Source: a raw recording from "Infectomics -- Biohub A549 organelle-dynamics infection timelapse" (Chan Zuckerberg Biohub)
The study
Live A549 human lung adenocarcinoma cells carrying a fluorescent organelle reporter are imaged in 3D over time on a combined label-free and light-sheet microscope (Mantis). With this marker, the archive holds uninfected control (12 fields), Dengue virus MOI 5 (12 fields) and Zika virus MOI 5 (6 fields, all from well C2).

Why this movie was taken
It is one field of the Zika virus, MOI 5 condition, in a collection made to follow organelles during infection; it was not chosen for what it shows. Top panel: green, SEC61B (endoplasmic reticulum), a projection that may not span the whole cell depth, gamma 0.7, fixed contrast; the brightest parts can saturate. Bottom panel: label-free phase of the same field, one plane. A viral sensor (magenta) is listed, but this well shows only background there, so no channel tells which cells are infected. 50 frames, 30 min apart, from 4 h to 28.5 h after infection (taking the archive's hours post perturbation as the first frame). 0.170 µm per pixel. No correction for bleaching, drift or focus. Fields of one well may overlap and are not independent replicates.

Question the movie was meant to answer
Do the endoplasmic reticulum and the cells' shape, number or behaviour change over this period after Zika virus is added, and if so how and when?

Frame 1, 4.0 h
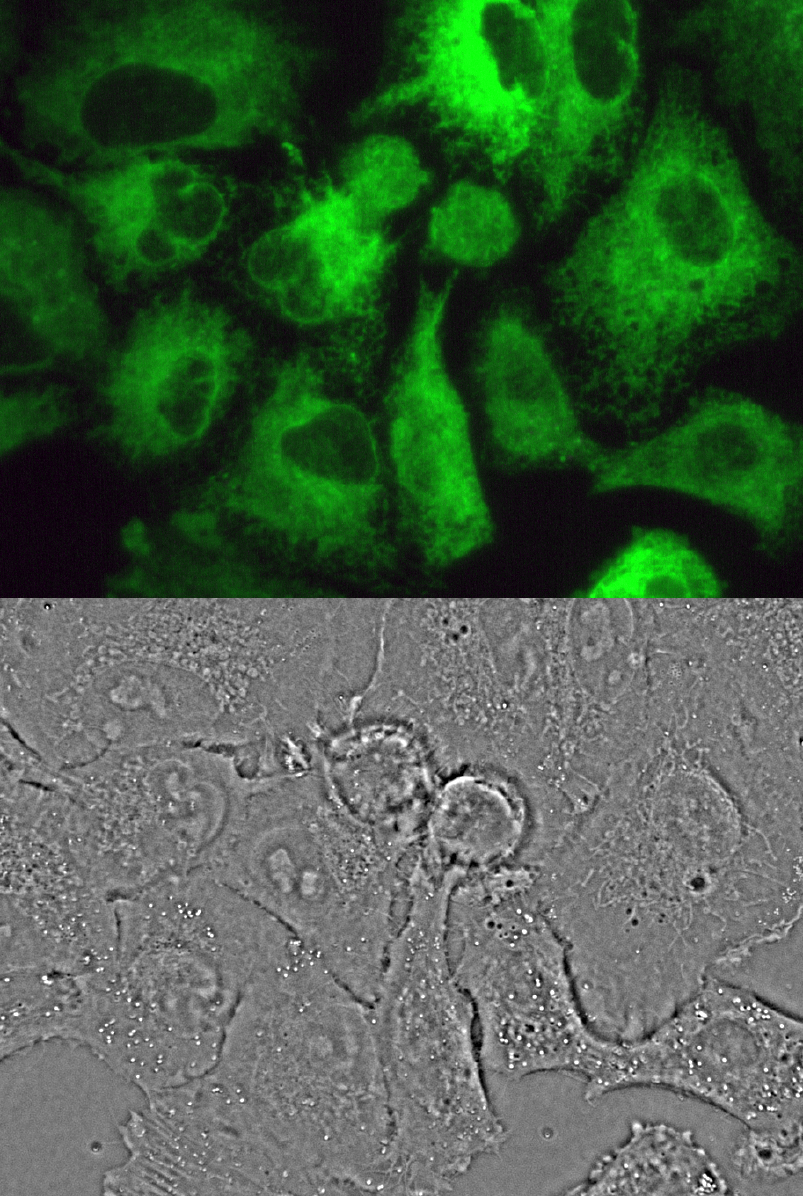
These A549 cells spread an endoplasmic reticulum (ER) that is one continuous membrane, running from the nuclear envelope through dense perinuclear sheets into peripheral tubules. SEC61B belongs to the channel that passes newly made proteins into or across this membrane. Zika virus depends on the same organelle: in other work, its polyprotein is translated at the ER, its RNA is copied in pockets of ER membrane, and new particles bud into the lumen. The experiment asks whether that use eventually reorganizes the ER or harms the cells.

At 4 h, most cells are well spread and keep an ordinary ER, with SEC61B outlining nuclei and forming a lacy network toward the edge of the large cell on the right. Two cells pack SEC61B densely beside the nucleus, and several nuclei are lobed or indented. This early, such features more likely reflect cell-to-cell variation than viral remodelling, and infection cannot be assigned to any cell. Phase shows nucleoli, thread-like mitochondria and refractile granules, probably lipid droplets or other vesicles, abundant in only some cells. Two adjoining cells are rounded, with SEC61B spread through them and no clear nuclear outline; they may be daughters of a recent division, though detachment or early death is possible. Whether they respread will help decide.

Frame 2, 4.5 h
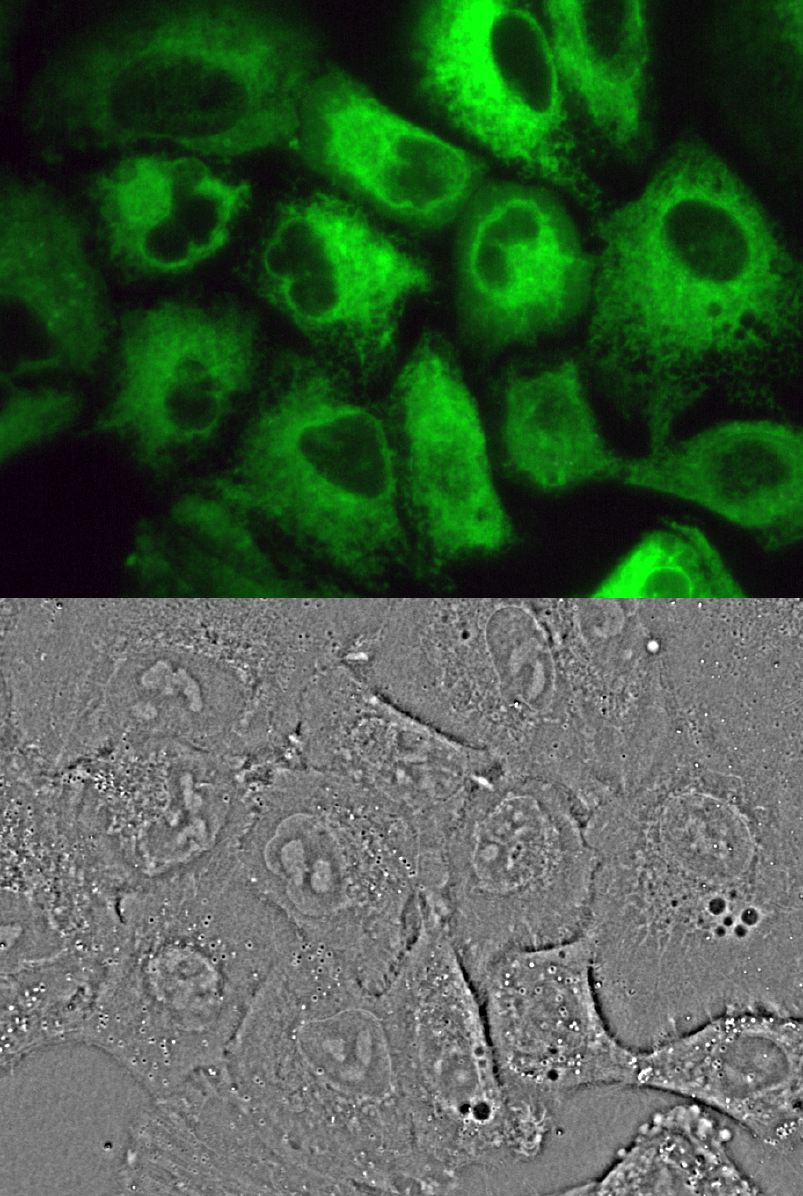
The two rounded cells have flattened and settled into interphase shape, which strongly supports their being daughters of a recent division rather than dying cells. Each now spreads a wide cytoplasm, and SEC61B outlines a complete nuclear envelope where no nucleus was clear half an hour ago. In other dividing cells, ER membrane wraps the chromosomes in late anaphase and telophase, so the envelope had probably formed already and became visible as the cells flattened. Both pack ER beside an indented nucleus; in the lower daughter it fills the concavity, probably around the centrosome. Here at least, lobed nuclei and dense juxtanuclear ER can accompany exit from mitosis and need no viral cause.

Just below, the elongated cell has pulled back its thin process, an ordinary shape change. Nuclear rims look sharper and several vesicles larger in phase, but focus has shifted, so neither is evidence of remodelling. Elsewhere, the ER keeps its ordinary layout.

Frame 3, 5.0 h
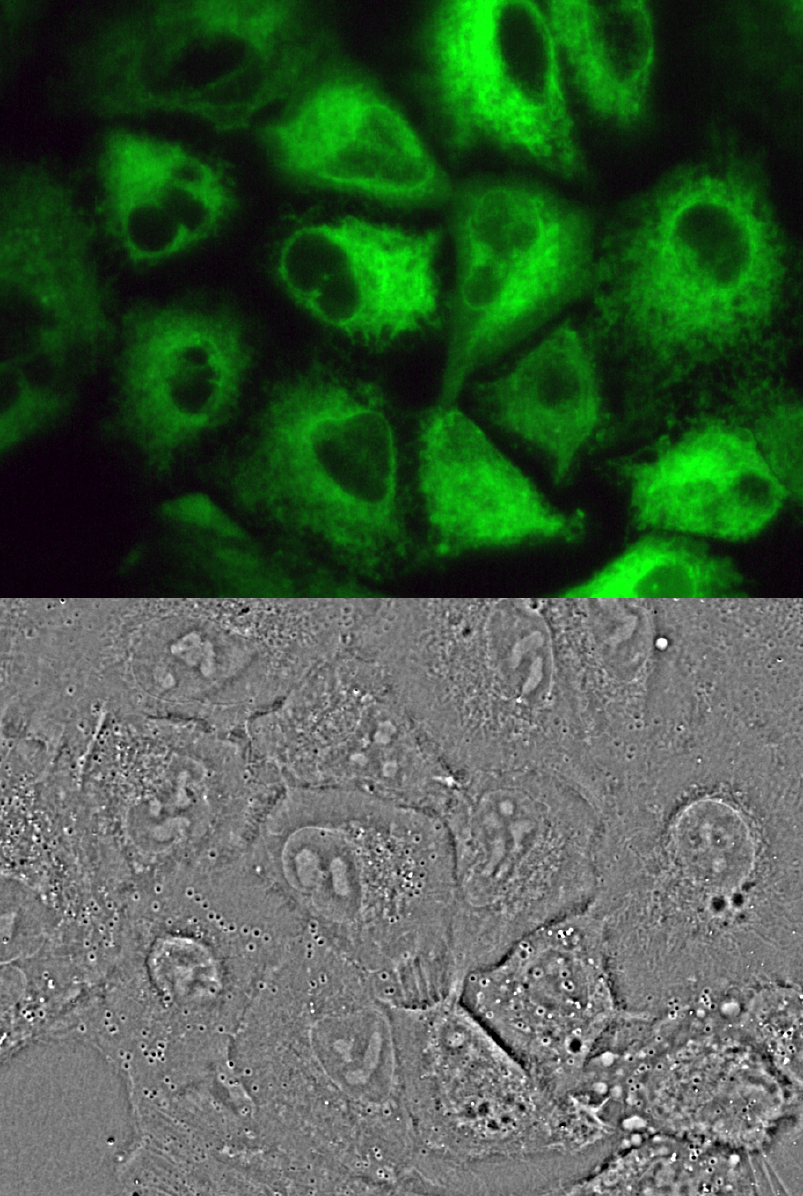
Neighbouring cells are reshaping and moving at their contacts, and the ER is redistributing with them. The lower daughter has polarised within half an hour, drawing its cytoplasm into a tapered tail that reaches the elongated cell below. SEC61B extends into the tail, probably carried by the moving cytoplasm and along microtubules. ER still fills the cleft of its nucleus, which now shows two connected lobes, while the upper daughter's nucleus has a smoother outline. This fits nuclei still changing shape as the cells spread.

At lower right, a spindly cell has lost its slender connection to the small dim cell and contracted. Its SEC61B signal is brighter, probably because the same ER is packed into a thicker cell rather than newly made. Phase shows rounded protrusions or vesicles around it; migration, early mitotic rounding or stress could all explain this, and later frames must decide. Other cells keep clear nuclear envelopes and reticular ER, so nothing here points specifically to Zika virus.

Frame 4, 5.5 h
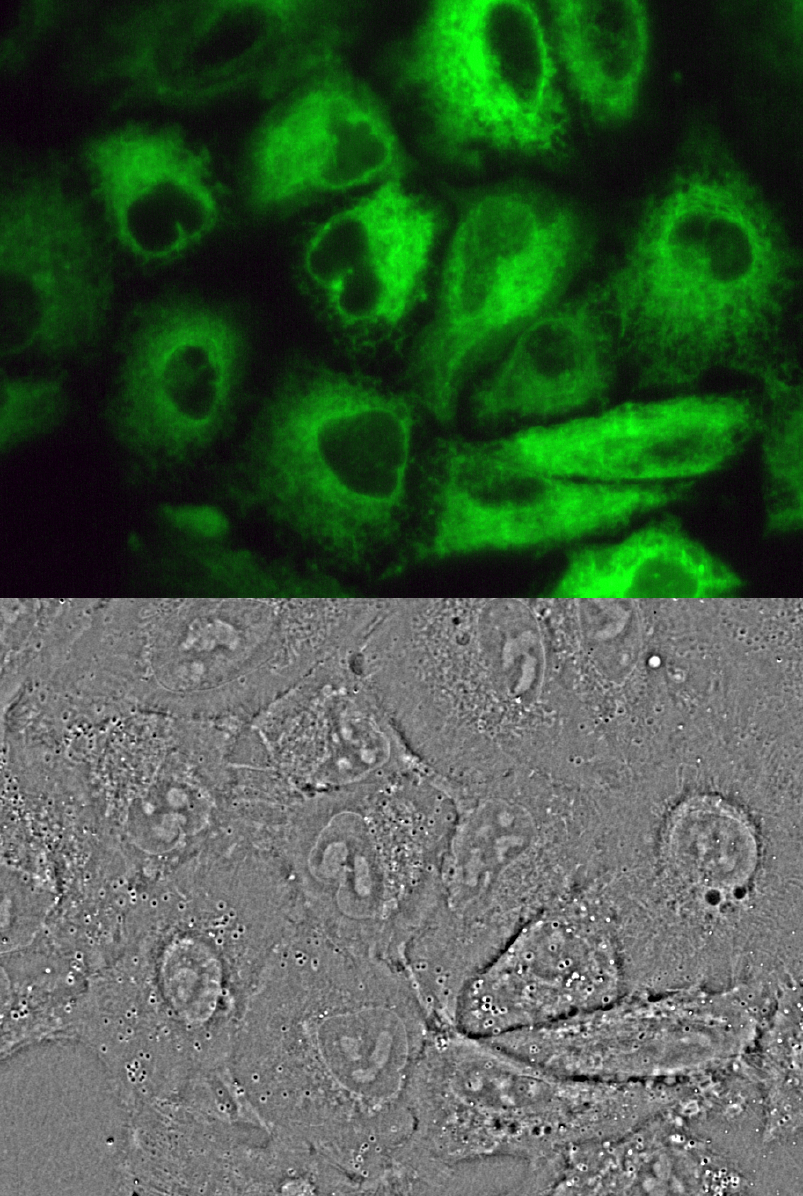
The contracted cell at lower right has re-extended, which argues against mitotic rounding or early death and favours migration. It now lies as a long spindle wedged between the small dim cell and the elongated cell, its leading end advanced toward the junction where several neighbours meet. Such a pull-in and re-extension probably reflects actomyosin contraction followed by new protrusion. SEC61B fills the spindle and outlines an elongated nucleus, so the ER has stretched with the cell. The elongated cell beneath has also lengthened alongside it, and its nucleus is now clear.

The daughters' nuclei are still changing shape: the upper one is again deeply cleft, with ER packed against the indentation, so its smoother outline at 5 h was transient, while the lower one looks longer and less divided. In the large cell on the right, SEC61B now notches the nuclear shadow, though phase shows a nearly round nucleus, so this is perhaps ER lying over or under it. Reticular ER persists elsewhere, with no sign specific to Zika virus.

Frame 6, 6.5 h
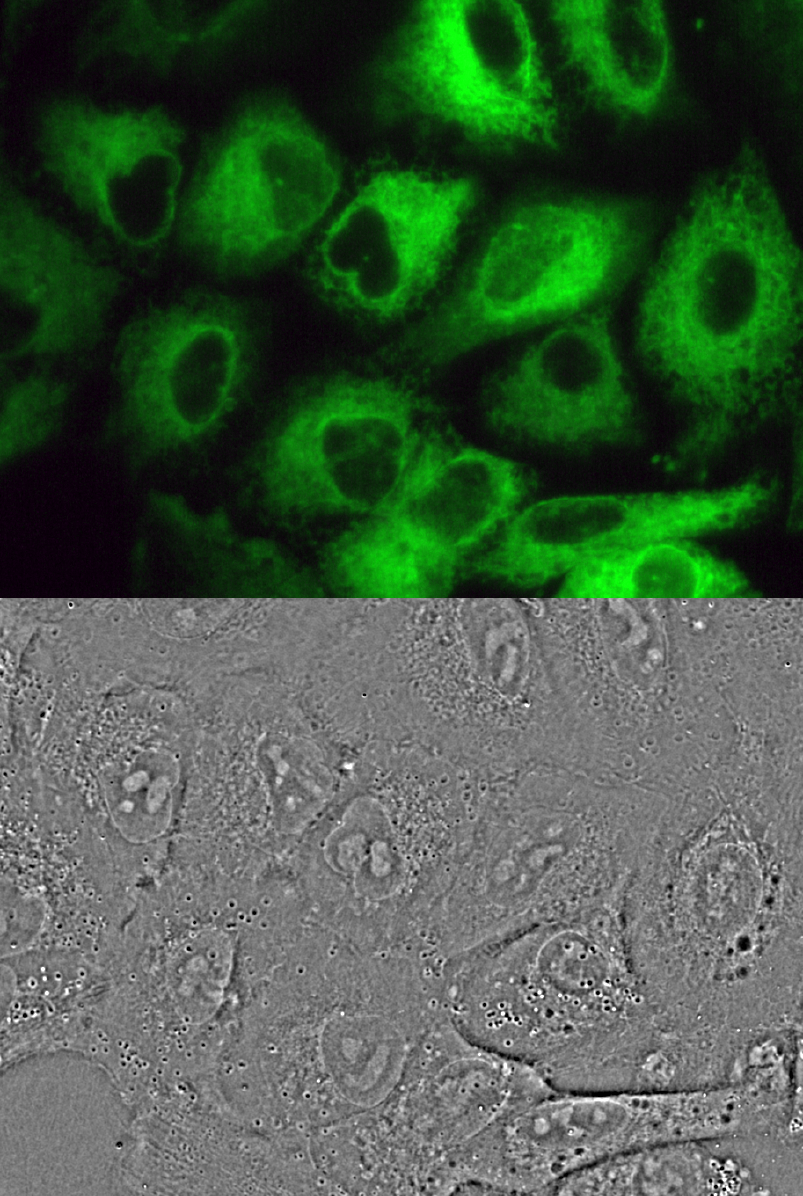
The bright spindle cell is migrating, and its ER travels and respreads with it. Its leading end pushes past the shared junction by 6.0 h, and by 6.5 h its nucleus has followed about 25 µm; the cell flattens against its large-nucleus neighbour, with a rounder nucleus and dimmer SEC61B. That dimming supports packing, rather than new synthesis, as the cause of the earlier brightness. Nucleoli in phase suggest that the neighbour left behind, with its long rear tail, is the elongated cell, although the two cells are hard to tell apart. Small SEC61B-positive bodies lie near the vacated ground and match rounded material in phase, perhaps fragments shed during retraction.

The large right-hand cell loses its nuclear notch by 6.0 h, favouring ER overlying the nucleus or a focal effect over a lasting fold. The tailed daughter's thin extension has broadened. Other nuclear indentations also smooth, and reticular ER persists, so this remains ordinary motility without evident viral remodelling.

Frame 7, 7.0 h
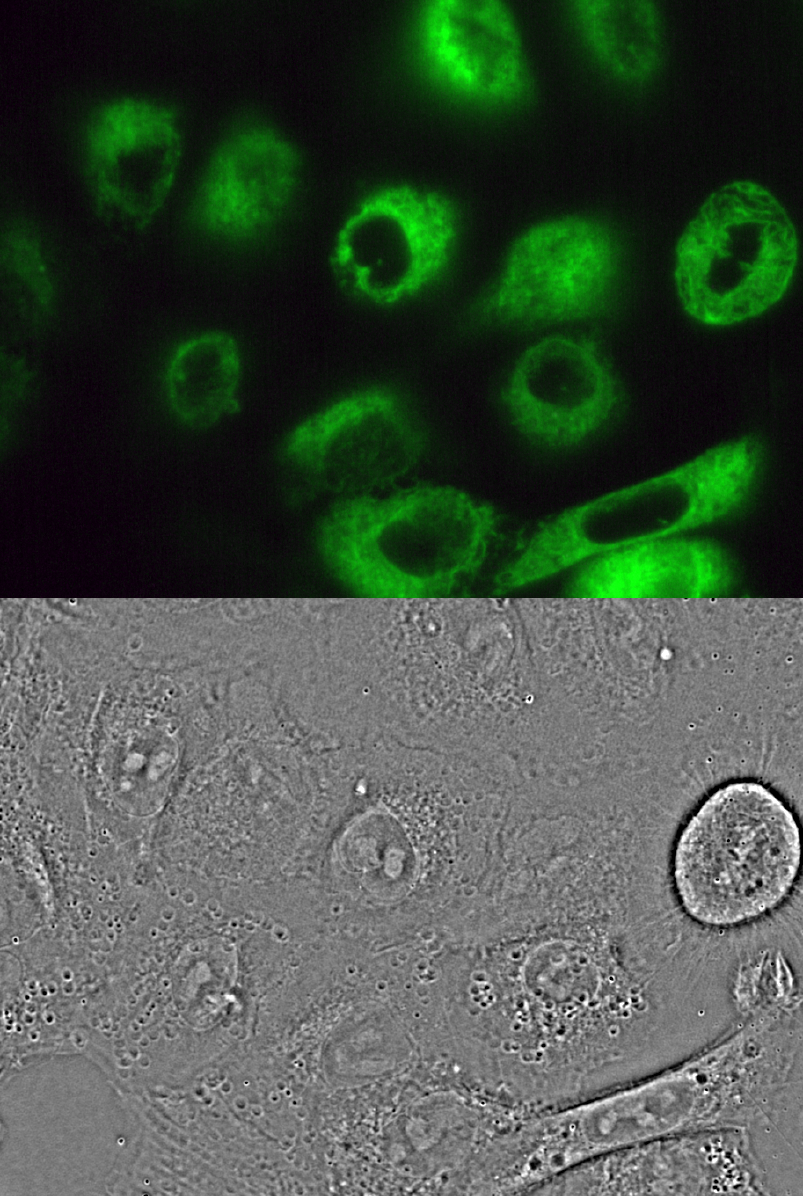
The large cell on the right has entered mitosis. Within half an hour it pulled in its spread cytoplasm and became a smooth, phase-bright ball, with fine retraction fibres radiating to its former footprint. SEC61B no longer outlines an oval nucleus; the ER now forms curved, layered strands around an irregular clearing with inward projections. In other mitotic cells, the nuclear envelope merges into the ER, and the ER is kept away from the chromosomes and spindle. The clearing is therefore probably that region, around prometaphase or metaphase, though no DNA marker confirms the stage. The mottled nucleus in phase at 6.5 h may already have been condensing its chromosomes. Organized ER and the lack of blebs argue against death; division would settle it.

The elongated cell has swung its far end toward the rounding cell, continuing to move. Elsewhere, peripheral ER seems lost because focus now lies higher in the flat cells; phase still shows them spread, so this is not evidence of viral ER collapse.

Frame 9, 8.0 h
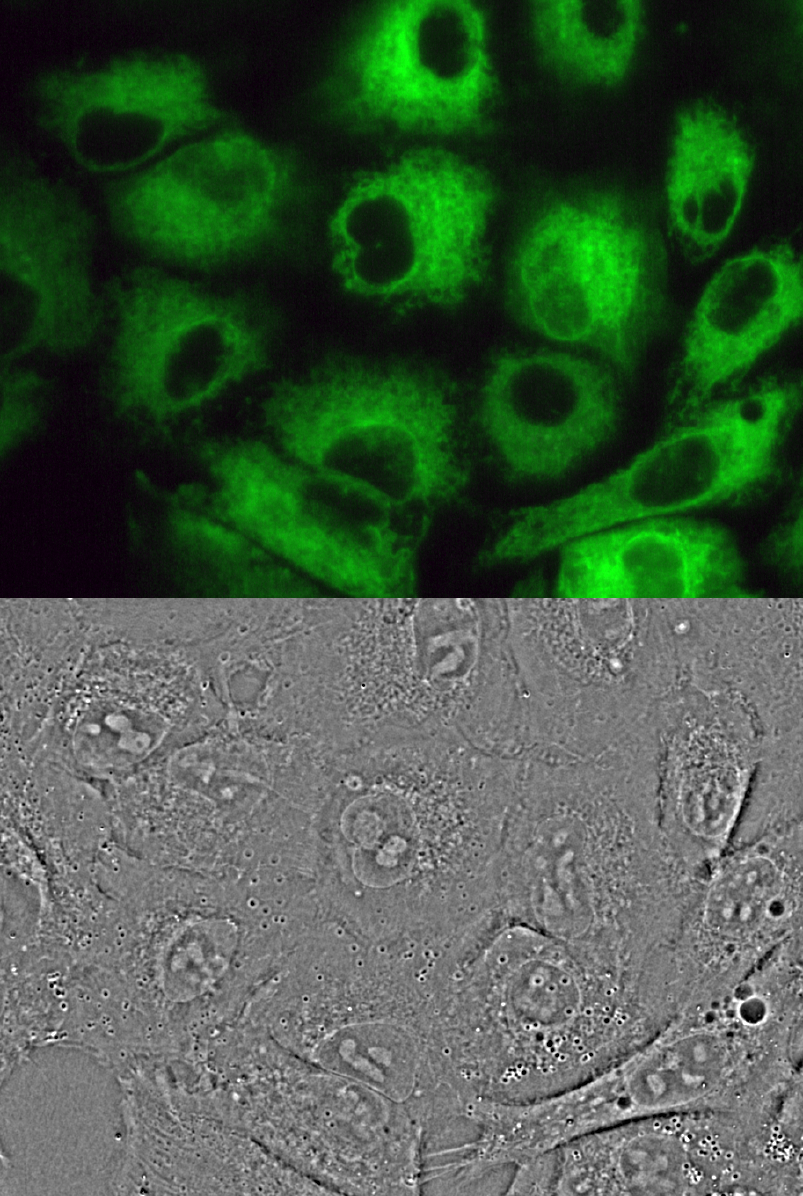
The rounded cell has completed division, confirming that it was mitotic rather than dying. By 7.5 h it had become two daughters, with SEC61B excluded from small, compact areas that were probably condensed chromosomes. Half an hour later these areas are larger, rimmed by SEC61B, and contain nucleoli in phase. The nuclear envelope has evidently re-formed, and the nuclei have probably swollen as import resumed and chromatin decondensed. The coarse mitotic ER layers have become a finer network, and both daughters are respreading. In the upper one, an ER-lined partition separates two unequal compartments, already divided at 7.5 h: a deeply cleft nucleus or perhaps a separate small one.

The migrating cell, the former bright spindle, keeps moving away from the elongated cell and squeezes along the large-nucleus neighbour toward the open gap. The elongated cell left behind has developed a round, SEC61B-free body near its tip, tiny at 7.5 h and now larger. It may be a macropinosome, vacuole or lipid droplet. Zika can cause vacuolation in other cells, but one body without an obvious ER rim is weak evidence. Peripheral ER is visible again elsewhere, supporting the focal explanation for its earlier loss.

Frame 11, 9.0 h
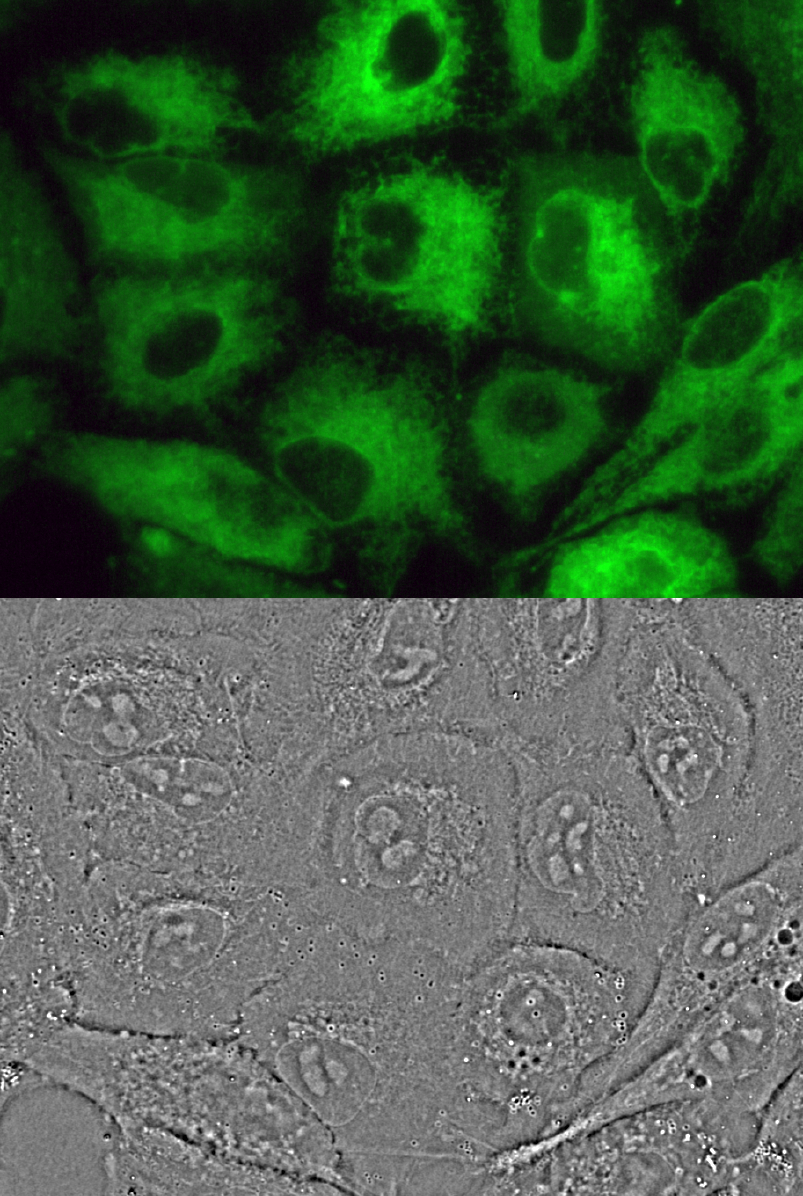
The daughters of the recent division are settling back into interphase. In the upper one, the SEC61B-lined partition is gone by 8.5 h, leaving one rounder nucleus with short internal strands. This favours a resolving envelope cleft over a separate small nucleus. The lower daughter draws its ER into a tail alongside the elongated cell, probably respreading along that neighbour.

The migrating cell has now crossed some 50 µm since 6.0 h: it is the granular cell that stretches over the edge of the open gap at lower left. The nucleus it slides past becomes rounder as the cells shift, perhaps because compression eases.

The elongated cell keeps its SEC61B-free body, now with smaller companions. Their dark phase contrast, opposite to the dense nucleoli, hints at fluid-filled vacuoles rather than lipid, though focus affects this. Similar bodies lie beside the lower daughter, so vacuolation deserves watching, but is not diagnostic of Zika.

Beside the large central cell, the tailed daughter of the 4 h division packs a sharp ER crescent against its nucleus, with bright spots on the envelope. It has carried dense ER on that side since it respread at 4.5 h, so the crescent is more likely its inherited polarity than new viral remodelling.

